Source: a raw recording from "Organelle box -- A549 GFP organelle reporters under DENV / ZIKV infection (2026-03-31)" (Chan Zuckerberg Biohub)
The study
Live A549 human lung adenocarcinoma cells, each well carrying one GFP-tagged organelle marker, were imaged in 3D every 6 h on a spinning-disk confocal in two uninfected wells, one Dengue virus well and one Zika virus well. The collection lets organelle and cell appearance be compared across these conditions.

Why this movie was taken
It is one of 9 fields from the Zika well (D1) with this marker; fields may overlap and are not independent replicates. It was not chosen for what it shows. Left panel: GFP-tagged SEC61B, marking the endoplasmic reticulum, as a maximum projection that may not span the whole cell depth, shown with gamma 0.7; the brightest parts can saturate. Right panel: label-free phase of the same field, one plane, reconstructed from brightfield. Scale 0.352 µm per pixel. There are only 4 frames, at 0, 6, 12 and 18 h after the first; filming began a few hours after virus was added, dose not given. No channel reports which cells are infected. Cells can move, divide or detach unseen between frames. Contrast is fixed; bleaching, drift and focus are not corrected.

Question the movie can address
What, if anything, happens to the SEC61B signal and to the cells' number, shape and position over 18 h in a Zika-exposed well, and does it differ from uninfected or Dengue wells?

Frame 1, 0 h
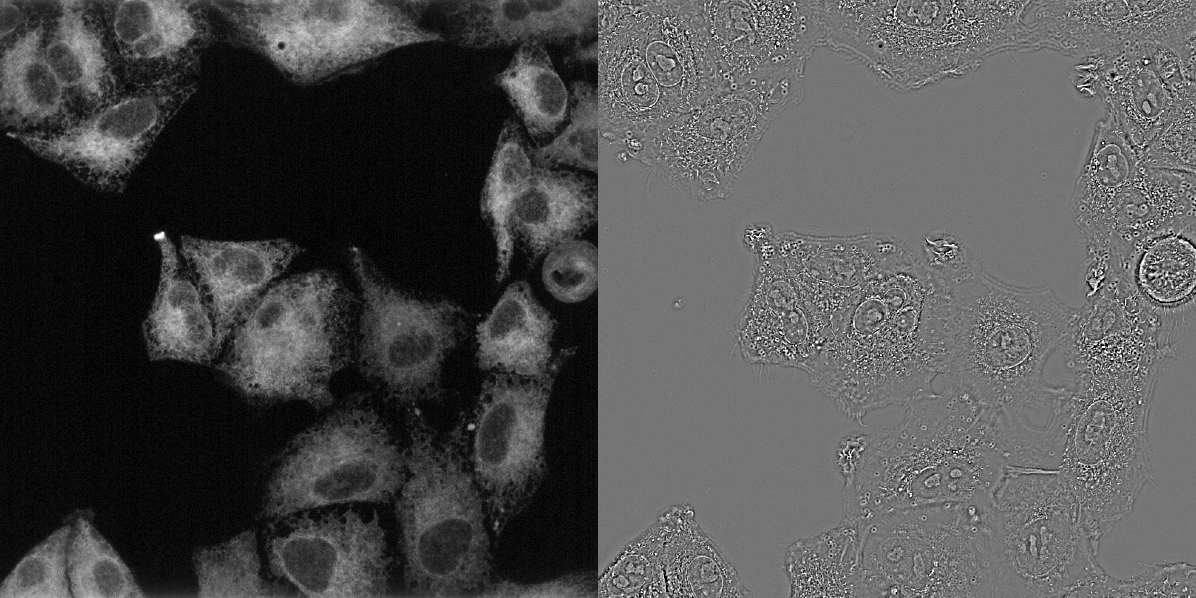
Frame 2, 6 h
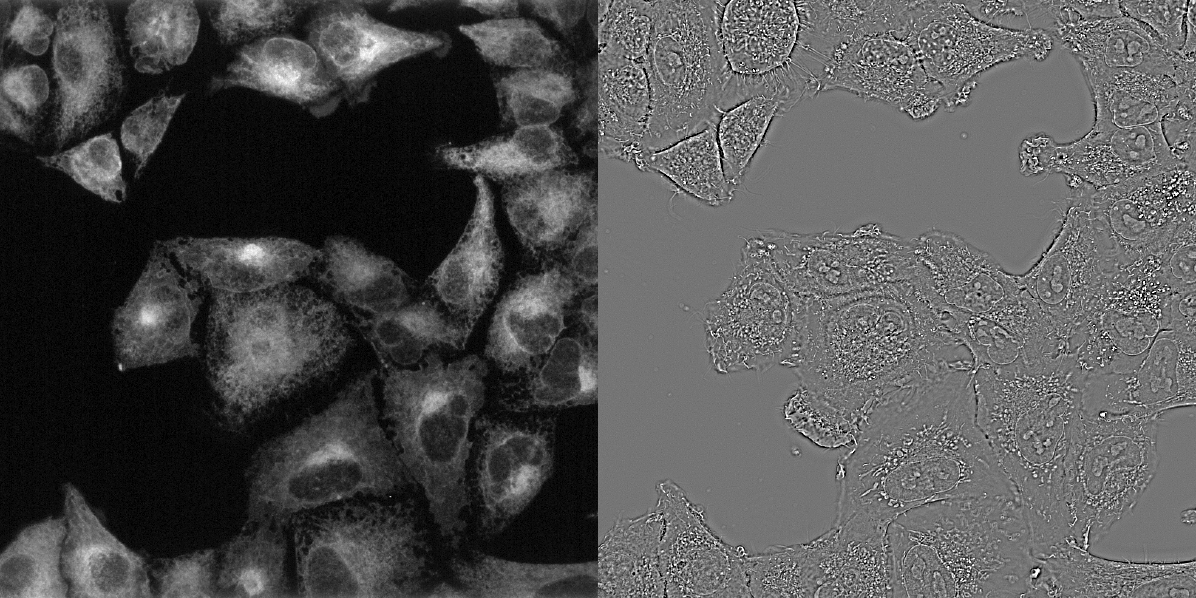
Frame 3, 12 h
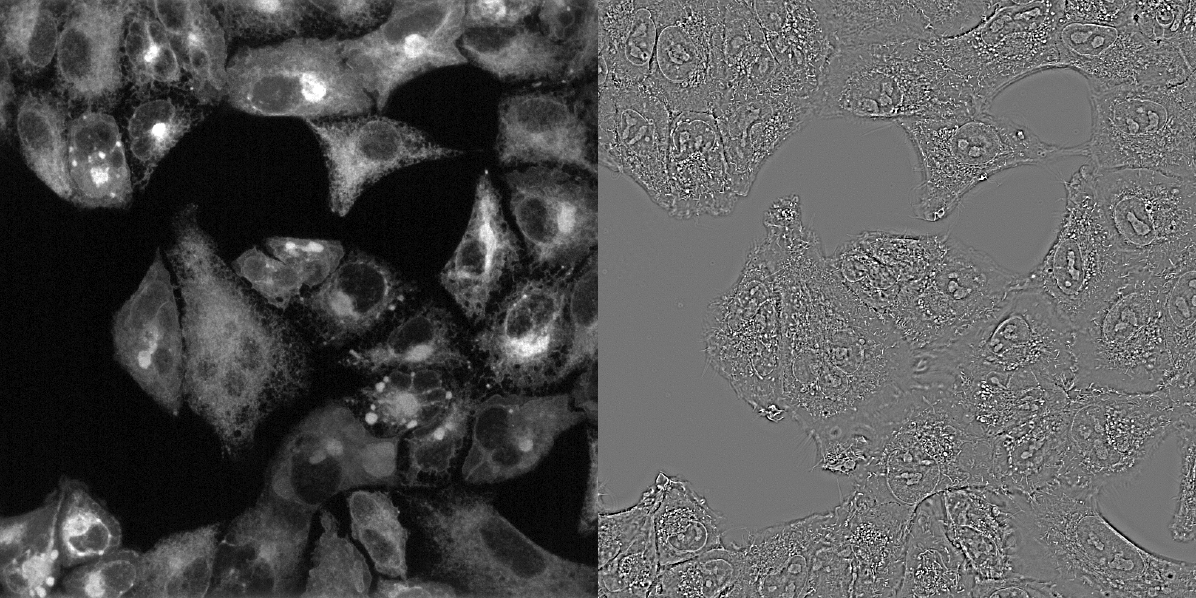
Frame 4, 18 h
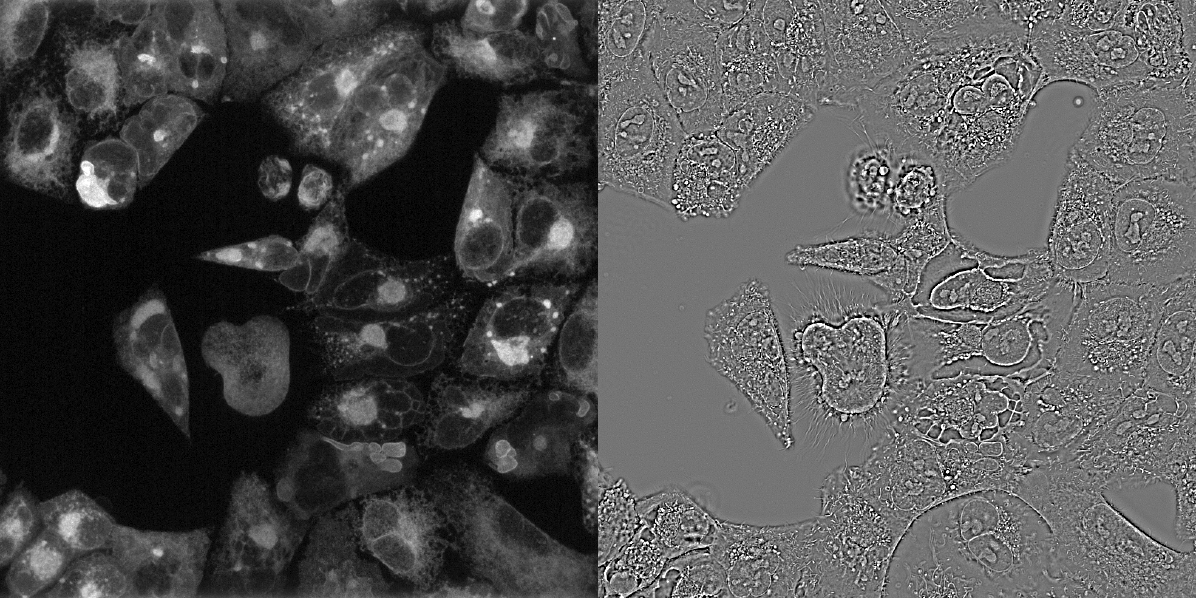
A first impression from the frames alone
The two conspicuous cells with even ER at 12 h are the ones that lose spread shape or disappear by 18 h. At 12 h both cells have lacy or even SEC61B and no mass. At 18 h the large one is retracted and bilobed with radial fibres, and the triangular one is replaced nearby by two small round cells. Many neighbours with dense masses remain attached. This reverses the simple expectation that remodelled cells round first. Uninfected cells may still enter mitosis while infected cells stop cycling, bystander cells may be dying, or cells at a free edge may retract more easily. Zika and Dengue are known from other work to modulate cell cycle and death. Only two cells are involved, and other lacy cells stayed spread.

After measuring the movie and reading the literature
One even-ER cell rounds; no general rule
In a Zika-exposed well, one large cell with several nuclei and a normal-looking internal membrane network pulled in its edges, perhaps to divide, but the idea that normal-looking cells are the ones that round up or vanish is not supported, because only 1 of 9 such cells that could be followed did so and cells with remodelled membranes also lost shape.

The decisive tests cannot be run: there is no DNA marker, caspase reporter, viral stain or minute-scale filming. The one test available for mitosis, the shape of the ER gap, came out against a simple case.

The first reader proposed that cells with normal ER at 12 h, not those with dense ER masses, lose shape or vanish by 18 h. Among about 9 mass-free cells that I could pair by position, 1 rounded and 8 stayed spread; among about 19 mass-bearing cells none fully rounded but 3 lost spread shape. By hand arithmetic, Fisher p is 0.32 for full rounding, 1.0 for any shape loss, and 0.11 if the untraceable triangular cell is counted as lost. The rule is not supported, and these counts concern one field only.

The large cell's retraction is seen. It keeps its place, never has a mass, and shrinks from about 1919 to 757-851 µm². Its smooth bright rim and radial fibres resemble an uninfected metaphase cell. Against mitosis, its ER has three shallow patches, matching in number its three earlier nuclei, where three mitotic-looking cells have one compact gap. Missing nuclear outlines are weak evidence, because ER over and under nuclei can fill their shadows in a maximum projection and single-plane phase can miss them. I put mitosis at about 50% and non-mitotic retraction at about 40%. The halved outline itself appears in both panels and is not explained by drift, saturation or projection.

The triangular cell's fate is unknown. Two shrunken, rough bodies lie 23-32 µm away, probably dying, but a spread group also moved into that space. Intensity could not decide.

Elsewhere, a Zika field 8 cell that was mass-free at 6 h is rounded, blebbed and mass-bearing at 12 h; whether mass or rounding came first is unseen. In Zika fields 0 and 2 fragmenting cells lie where cells with bright ER bodies were, with parentage unproven. Thus 0 of 3 other Zika fields show the proposed preference.

The nearest paper I opened reports abnormal mitosis and death of progeny in Zika-infected neural progenitors (PMC5180086). Dense perinuclear ER is published as the flavivirus replication compartment, and A549 tolerance of low-dose Zika is also published. The record reports no results, and one search found no paper on the dataset. Nothing new is established. Whether mass-free cells alone keep dividing is untested: the two clear mitotic-looking cells in the Zika fields were mass-free, but both predate the time when masses are common.

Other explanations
1) Non-mitotic retraction of the large cell (about 40%). For: free edge, three ER patches that match three nuclei in number. Against: smooth rim and even ER; the mass-bearing neighbour on the same edge stayed spread.
2) Early death of the large cell (about 10%). For: shrinkage. Against: no blebs or fragments, unlike dying cells in Zika field 2.
3) Triangular cell joined the upper group and gained a mass (35-40%). For: spread reticular cell there at 18 h; neighbour near (490,35) gained a mass in the same interval. Against: two mass cells already account for the two spread cells by position.
4) Triangular cell divided and both daughters died or stayed rounded (about 30%, within the 50%). For: two similar-sized adjacent bodies. Against: unequal ER signal, rough surface, no intermediate frame.
5) Mass-bearing cells lose shape as often. For: 3 of about 19 here; in Zika field 8 the cell at (447,235) is mass-free at 6 h and rounded, blebbed and mass-bearing at 12 h, so which came first is unseen; fragmenting cells in Zika 0 and 2 lie where cells with bright ER bodies were, parentage unproven.
6) Chance and selection of two striking cells: p = 0.11 to 1.0 on the counts above.

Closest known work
Nearest opened: PMC5180086. Live imaging of Zika-infected human neural progenitors shows abnormal and multipolar mitoses and death of progeny. Same: possible abnormal mitosis and a possible dying pair in a Zika culture. Differs: progenitors at 24-72 h, histone marker, at least 500 mitoses per condition; here one A549 cell, already multinucleate at 0 h, with no DNA or infection marker.
PMC10754076 (opened): flaviviruses concentrate ER in large perinuclear compartments with viral proteins and dsRNA. Same: dense ER masses. Differs: other ER reporter, viral staining; no rounding by mass status in the passages read.
PMC7349056 (opened): wild-type A549 keep confluency over 6 days of low-dose Zika; RIG-I-deficient cells undergo apoptosis. Same: cell type and virus. Differs: population measures over days.
PMC6177207 (opened): survival of flavivirus-infected cells depends on BCLXL. Differs: no ER state or rounding in the passages read.
Not opened, abstracts only: PMC9106588 and PMC10104879 (mitotic rounding); PMC7150866 (bystander death in La Crosse virus infection).
Left as new: nothing established; only the untested question whether mass-free cells alone keep dividing.

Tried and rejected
Summed GFP to match the triangular cell with its descendant (1753 at 12 h; 2067 and 1696 for upper cells, 482 for the pair at 18 h): undecided and invalid on maximum projections.
High-relief phase objects as a death count: at 18 h Zika 17, 10, 9, 15; uninfected 3; Dengue 7; it also flags clefts and edges, so not a death count.
Fixed-circle ER gap was badly placed and one circle missed its cell; repeated with cell masks, where it detected the single gap in three mitotic-looking cells and the retained nuclei in the blebbed cell, and spoke against simple mitosis for the large cell. Hand polygons for spread cells include edge background, so their largest low patches are not nuclei.
Fisher tests on assumed counts: replaced by traced counts.
Drift, saturation and splicing: no sign that they caused the shape change.

